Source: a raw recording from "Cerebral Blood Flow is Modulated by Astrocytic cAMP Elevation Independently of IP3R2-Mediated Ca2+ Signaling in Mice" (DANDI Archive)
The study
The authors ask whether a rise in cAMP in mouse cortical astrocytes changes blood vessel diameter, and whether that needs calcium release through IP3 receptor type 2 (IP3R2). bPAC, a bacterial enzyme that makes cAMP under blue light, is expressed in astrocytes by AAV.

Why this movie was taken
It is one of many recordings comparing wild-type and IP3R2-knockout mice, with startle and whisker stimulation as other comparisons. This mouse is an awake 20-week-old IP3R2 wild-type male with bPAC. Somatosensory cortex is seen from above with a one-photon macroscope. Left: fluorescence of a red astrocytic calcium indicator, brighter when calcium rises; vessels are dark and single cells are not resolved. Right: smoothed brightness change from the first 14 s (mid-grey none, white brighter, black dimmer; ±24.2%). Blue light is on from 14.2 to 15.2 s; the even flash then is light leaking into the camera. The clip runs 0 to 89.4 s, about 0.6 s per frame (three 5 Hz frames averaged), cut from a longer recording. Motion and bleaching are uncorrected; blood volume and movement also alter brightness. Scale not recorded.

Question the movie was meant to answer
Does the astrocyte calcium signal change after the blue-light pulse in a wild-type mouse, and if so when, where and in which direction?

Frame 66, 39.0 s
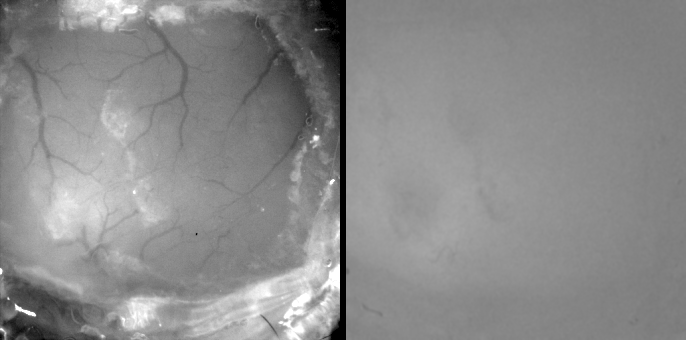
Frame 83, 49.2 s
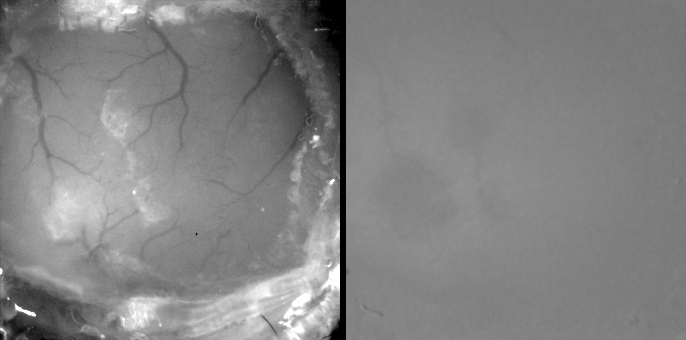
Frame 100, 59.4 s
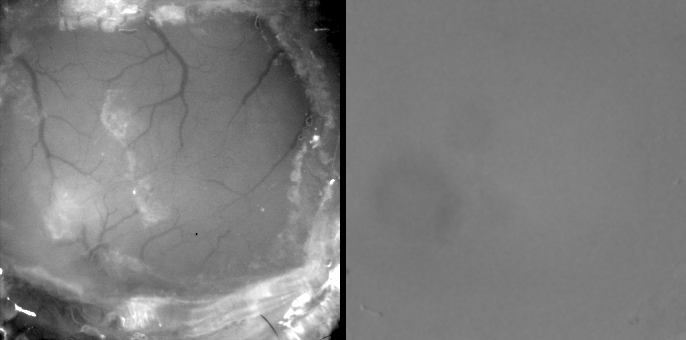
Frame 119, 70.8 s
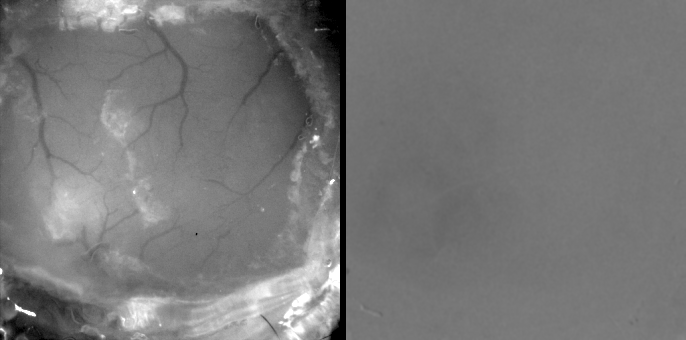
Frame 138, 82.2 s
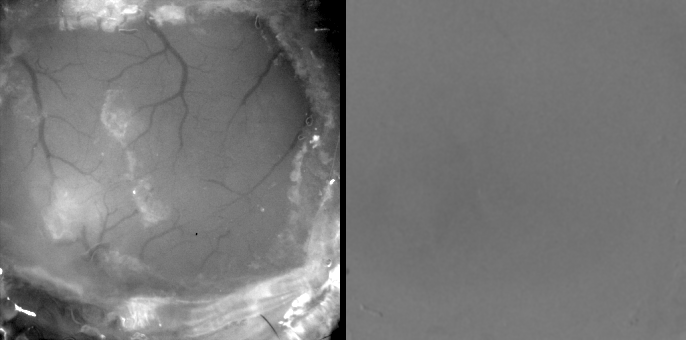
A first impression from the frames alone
A smooth round dip forms at the core, becomes a dark-rimmed ring, then fills in from the centre while the dimness shifts outward. Seen: during the light response the core's weaker gain has crisp internal detail following the raw bright patch. From about 40.8-43.2 s this gives way to a smooth disc that cuts across surface vessels and is wider than the crisp patch. By 53-58 s the rim is darker than the middle. At 61-64 s it is a ring with a lighter centre. From 66 s the dimness reaches toward the lower central patch, and by 76-82 s it lies mainly between core and patches while the core is relatively lighter. The earlier notes treat this as a dip that becomes diffuse and say there is no travelling front, so they do not explain the centre-first recovery. Inference: a slow, delayed depression may start where expression is densest and relax from the centre outward, through calcium undershoot or store depletion, a diffusing signal such as adenosine or potassium, or local blood volume. The smooth outline suggests a deep or diffusible source. Centre recovery argues against permanent bleaching. The apparent outward movement may only be different recovery times at fixed places.

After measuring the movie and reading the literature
Calcium signal switches off at the centre first
In one mouse, in both of its two light-pulse recordings, the bright astrocyte signal set off by a one-second blue pulse fell back to its resting level in a round central patch several seconds before it did so in the cortex around it; the centre did not recover first, as the first reader had thought.

A one-second blue pulse makes the astrocyte calcium signal of this wild-type mouse flare in the lower left. The first reader saw, 40 s later, a dim disc that became a ring, filled from its centre and moved outward. Half of that stands.

The disc is real in 2 of 2 pulse recordings of this mouse. Pixels matched for pre-pulse event, early response and plateau differ by 0.00 before the pulse and -1.44% at 53-58 s; none of 108 other, overlapping placements comes near. Averaging three frames and smoothing cannot create a patch lasting tens of seconds and can only blur its edge. The choice of baseline did mislead: an event at 0 s lifted the zero, so at 53-58 s the disc is back at rest rather than below it. Real dimming, about 2-3%, comes from 61 s, and bone fades by up to 1.2%. The excerpt ends at 89 s, so full recovery cannot be seen.

The centre does not recover first. It stays near -3% to the end while the surround sinks to meet it: matched outside pixels catch up by 70 s here, though not fully in the other recording. The pale middle is mostly lower sensitivity already present before the pulse. Spread beyond the disc is weak once response size is matched (-0.36%), so a travelling front is not shown.

Results against a general rule: the centre-first order appears in 0 of 2 other wild-type mice. What those mice share, making 4 of 4 wild-type recordings, is deeper late dimming where the early response was stronger. The one knockout lacks it but barely responded.

Late events are relatively weaker in the west than the east in 7 of 9 cases after 50 s, against 1 of 9 from 22 to 48 s. One of the largest late events, however, was not reduced in the core against its own pre-pulse size. Reduced responsiveness is a hint only.

Cause is untested. Exhausted calcium stores or desensitised release after the strongest drive is my best inference, about 0.4. Blood volume, about 0.3, is the main rival, because astrocyte cyclase activation raises cortical flow; visible vessels did not darken in the disc, but capillaries are unseen. Permanent bleaching is disfavoured here, less so in the second recording.

The source paper could not be read; its record does not mention this. The nearest opened paper, PMC12440239, discusses falling astrocyte activity with long stimulation and possible store depletion. Left as new is the spatial order in living cortex, in one mouse. A calcium-insensitive channel, haemoglobin reflectance and more mice would decide it.

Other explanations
1. Blood volume, about 0.3: astrocyte cyclase activation raises cortical flow (PMC12554215), and blood absorbs. For: slow 2-3% dimming, only in responding animals. Against: vessels in the disc became slightly less dark than tissue (+0.1 to +0.4%); sharp edge. Capillary volume is not excluded.
2. Permanent bleaching or photoconversion by the blue pulse, exposed as calcium falls, about 0.1. For: core stays near -3%, and bone fades by 1.2%. Against: in this movie matched outside pixels reach the disc's level by 70 s; in 16130079 they do not fully (-0.8% remains), which partly supports it. The indicator is not named, so photoswitching early after the pulse is open.
3. Fixed gain from bright calcium-insensitive background: explains the pale ring centre and early crisp hole; cannot make a negative patch in a positive surround.
4. Motion, focus, saturation, under 0.05: drift 0.1 px or less here; focus not measured.
5. Diffusing signal (adenosine, potassium) rather than fixed delays, about 0.1: adding radius raised R2 from 0.16 to 0.60 in 16130079 but from 0.59 to 0.59 here. Not supported in this movie.

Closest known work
Nearest: PMC12440239 (opened, passages), optogenetic (ChR2) astrocyte calcium in slices; cites modelling in which longer stimulation lowers calcium spiking, potentially by store depletion. Same: activity lost after strong drive. Left as new: centre-first spatial order in living cortex after a cAMP pulse.
PMC12554215 (opened, passages): cyclase DdPAC in cortical astrocytes raises blood flow (1.5% in wild type, p=0.07, 10 min light). Supports the blood rival; no calcium map in the passages read.
PMC6981284 (opened, passages): noradrenaline-driven astrocyte calcium and slower cAMP in awake mice; cAMP is read, not driven; no outward undershoot in the passages read.
PMC10487464 (opened, passages): Opto-Gq astrocyte calcium and vessel size; no undershoot in the passages read.
PMC13167472 (abstract only): many red indicators photoswitch in blue light.

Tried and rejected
Gain-divided kymographs gave contradictory crossing times depending on the gain used; matched pixel pairs were used instead. Crossing-time maps are stepped by brain-wide fluctuations, so no front speed is given. Centre-first recovery was tested and dropped. Vessel darkening was sought in the disc and not found. 'Below baseline' at 53-58 s was withdrawn after re-zeroing to quiet time. Blunting of events was narrowed to a west/east ratio after all events were counted. The random-centre test with a filled disc could not pair enough pixels here and was rerun with the rim. The disc centre (68,200) was chosen by eye.

